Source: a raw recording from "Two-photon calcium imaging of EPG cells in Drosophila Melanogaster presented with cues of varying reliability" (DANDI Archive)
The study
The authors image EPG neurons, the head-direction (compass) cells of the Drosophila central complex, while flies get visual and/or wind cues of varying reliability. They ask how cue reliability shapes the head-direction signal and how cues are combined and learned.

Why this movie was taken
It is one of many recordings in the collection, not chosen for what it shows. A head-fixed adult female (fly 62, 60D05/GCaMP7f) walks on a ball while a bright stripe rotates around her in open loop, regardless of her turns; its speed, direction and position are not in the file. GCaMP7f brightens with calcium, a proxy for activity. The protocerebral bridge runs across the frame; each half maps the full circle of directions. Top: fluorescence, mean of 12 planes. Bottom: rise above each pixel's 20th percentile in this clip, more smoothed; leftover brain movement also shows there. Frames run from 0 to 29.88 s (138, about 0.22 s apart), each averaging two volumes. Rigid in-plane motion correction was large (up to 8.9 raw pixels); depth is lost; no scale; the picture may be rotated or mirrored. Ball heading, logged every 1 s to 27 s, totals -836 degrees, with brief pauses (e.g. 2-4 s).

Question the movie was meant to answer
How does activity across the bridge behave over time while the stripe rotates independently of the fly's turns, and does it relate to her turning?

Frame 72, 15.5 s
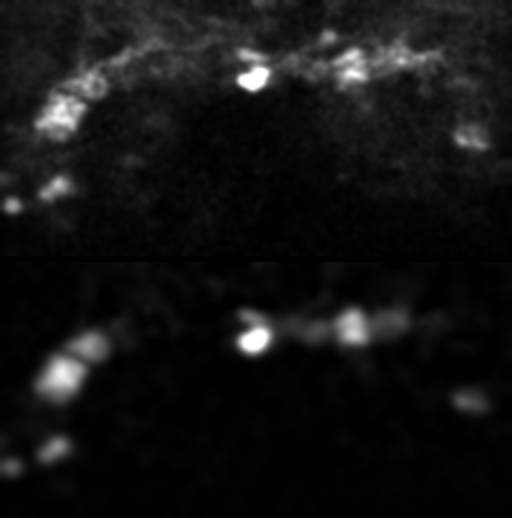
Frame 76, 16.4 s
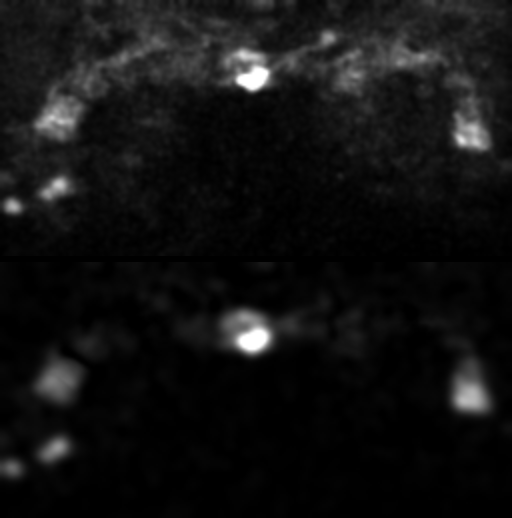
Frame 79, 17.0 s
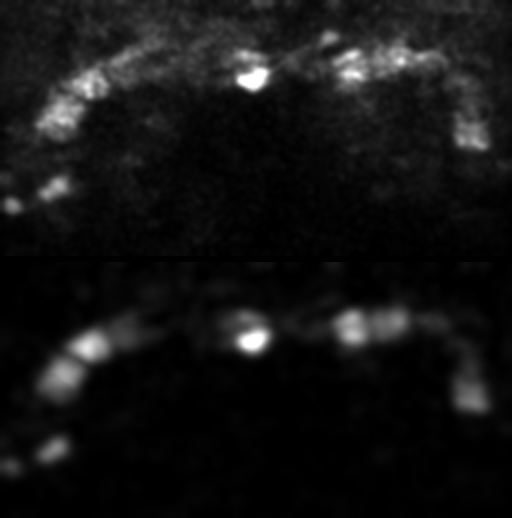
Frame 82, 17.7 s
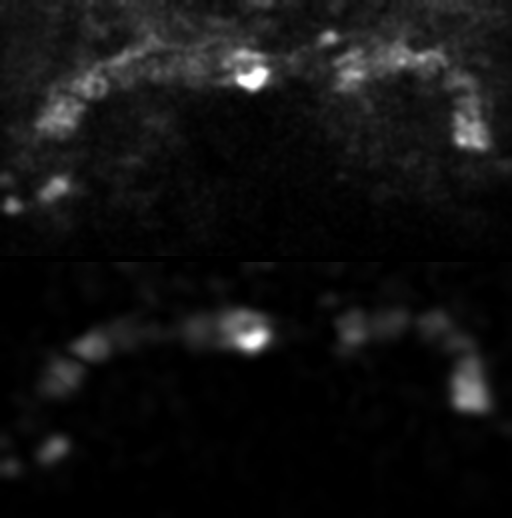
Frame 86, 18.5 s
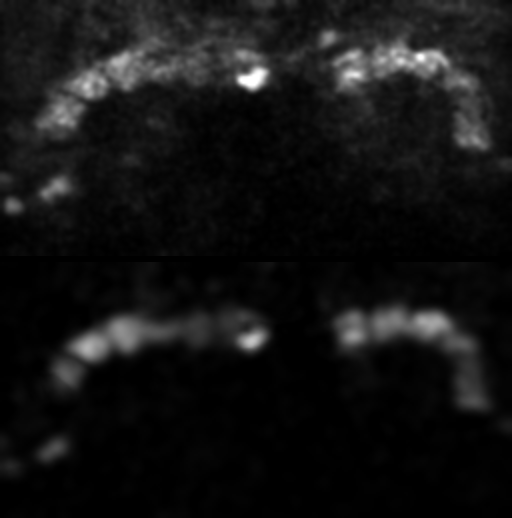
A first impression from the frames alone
The heading signal seems to split at one ring position, and its parts converge from both sides on the opposite one. Frames: the notes treat 15-22 s as two rivals alternating, but the whole movie suggests a simpler order. From the lateral-end heading, one component creeps backward across the wrap-around: far lateral end and midline patch at 14.4-16.4 s, just outside the midline patch at 17.9 s, inner part of half A at 19.6-20.3 s, then mid-half by 21.2-22.2 s. A second, intermittent component appears forward of the start: beside the lateral end at 15.5 s and up to one or two glomeruli further by 18.5 s. By about 20 s both occupy the same mid-half territory. The lateral heading then ignites again. A similar order, with a much weaker backward part, runs from 2.6 to 11.3 s. At 25.5-29.9 s the backward creep repeats about 11-11.5 s after its last occurrence, with forward flares at 27.3-28.8 s. Inference: one input could move steadily backward (possibly the stripe) while another pushes forward (possibly self-motion or network dynamics). The ring would then carry both instead of averaging them. A single erratically moving bump with lingering GCaMP is the main alternative.

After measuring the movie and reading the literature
Compass activity drifts one way, flares the other
In one 30-second recording of a walking fly circled by a moving stripe, compass activity drifted twice the same way round the ring; during one of those drifts three flares reached the other way, and both then filled the opposite side, but the cause could not be tested.

Stripe position and fast yaw, which would decide the cause, are not in the file. The tests that could be run did not establish the reader's interpretation. What follows separates what is seen from what is inferred.

SEEN, in one clip of one fly. The compass should hold one bump, repeated in each bridge half. Unrolled, both halves carry the same pattern. Activity drifts backward from the lateral heading in 2 of 3 cycles, at -21 and -23 deg/s, with ordered onsets in the first. A narrower tracking window loses both, and the first cycle shows no backward trend. During one drift, three flares reach progressively further forward and the drifting side dips at 3 of 3 (r=-0.64); the next cycle does not repeat this convincingly (r=-0.24). Both parts occupy the opposite ring region at 19.5-22 s, once. The clean cycle is absent from 0 of 5 other movies in the sense that none shows it, including this fly's second trial.

COULD PROCESSING MAKE IT? Averaging two volumes per frame and GCaMP7f decay can make hopping between sites quicker than about half a second look simultaneous. Averaging 12 planes can overlay neighbouring glomeruli and hides depth movement. I normalised each position to its own range, which amplifies dim regions, though the unnormalised map shows the same pieces. I ordered the ring slots and chose windows partly from this clip, so they are not blind. A 30 s excerpt leaves fewer than three cycles. Matched changes across halves and small residual shifts argue against motion as the main source.

INFERRED. Rotating stripes can sweep this signal in other flies. If the stripe pulls backward and turning pushes forward, both near 30 deg/s, they would meet at two opposite positions each cycle. Against this: she also turned at -31 deg/s; the drift is slower than 30; a yaw-driven component fits better backward (0.398 versus 0.316); a stationary component fits as well as the drift; the two-component fit is unselective; and the direction calibration from fly 18 is nearly tied in normal gain. Roles could be reversed, or one poorly anchored bump may hop. Two-bump fits are no commoner here (38%) than in other open-loop movies (32-40%). Deconvolution suggests overlap, while the seesaw suggests alternation.

KNOWN. The nearest paper opened is the source, PMC12321575: cue conflict and unpredictable bumps, but no such split in passages read; Extended Data Fig. 7 was not seen. What is left as new is one well-ordered example of a familiar conflict, with cause untested.

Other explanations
1. Roles reversed: the backward drift follows her turning, and flares come from the stripe or network. About 25%. FOR: best single yaw model is backward; she turned about -230 deg during the first drift (-24 deg/s from logged yaw) against -21 deg/s measured. AGAINST: during her fastest turning (5-9 s) activity moved forward.

2. One unstable, poorly anchored bump that hops, with slow GCaMP7f making sites overlap. About 30%. FOR: 3 of 3 main flares alternate with the drift; one-bump fits have median R2 0.93; the same fly's other trial is disordered. AGAINST: after deconvolution (assumed tau 0.4-1.0 s) both sectors show positive drive in 28, 23 and 19 of 33 frames, but noise and broad bumps can produce this; two ordered drifts.

3. Brain or depth motion: about 5%. AGAINST: changes match across halves in ring order.

Remaining 5%: other causes. Separate question, stable coexistence of two bumps ('carries both'): about 15%. Two bumps are preferred in 38% of frames here, but in 32-40% of frames in the other four open-loop movies and 23% in closed loop. Poor one-bump fits (R2<0.7) are commoner in fly 62 (0.14, 0.20) than elsewhere (0.01-0.11).

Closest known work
PMC12321575 (opened, keyword passages) is nearest: same dataset and neurons; visual cue and self-motion in conflict, bump following or ignoring a shift, unpredictable dynamics in inverted gain. Left as new: the time order in one open-loop clip, backward drift with alternating forward flares and one convergence.
PMC11365315 (opened, keyword passages): model with averaging at small and winner-take-all at large conflict; says compass neurons follow one of two stripes. Simulation.
PMC9729112 (opened, keyword passages): bar rotated in open loop at about 18 deg/s with EPG imaging; no split in those passages.
PMC5440168 (opened, keyword passages): one E-PG bump per bridge half, which explains the doubled pattern across halves but not a split within one.
PMC12724720 (opened, no keyword match).
PMC5955911, PMC3866453 (abstracts only): models under conflicting inputs.
PMC4704792: not in the open collection, unchecked.

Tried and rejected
Population-vector phase: failed on fly 64's visible 185 deg/s sweep (0.8 deg/s in the still period), not used for speeds. Per-frame two-bump fits: not specific. Constant-speed sweep: recovers visible sweeps in flies 63 and 64 but gives 0 deg/s for the same fly's other trial, despite a 3.9 s recurrence. Two-component sweep: unselective. Narrow-window tracker: fails. A 20 deg/s stripe with fixed offset: fits local slope but not the autocorrelation (about -0.5 at 17.4 s); 20 deg/s also appears in fly 63 although Methods list 30 as slowest, unexplained. Not run: the full raw block, stripe position, single planes.

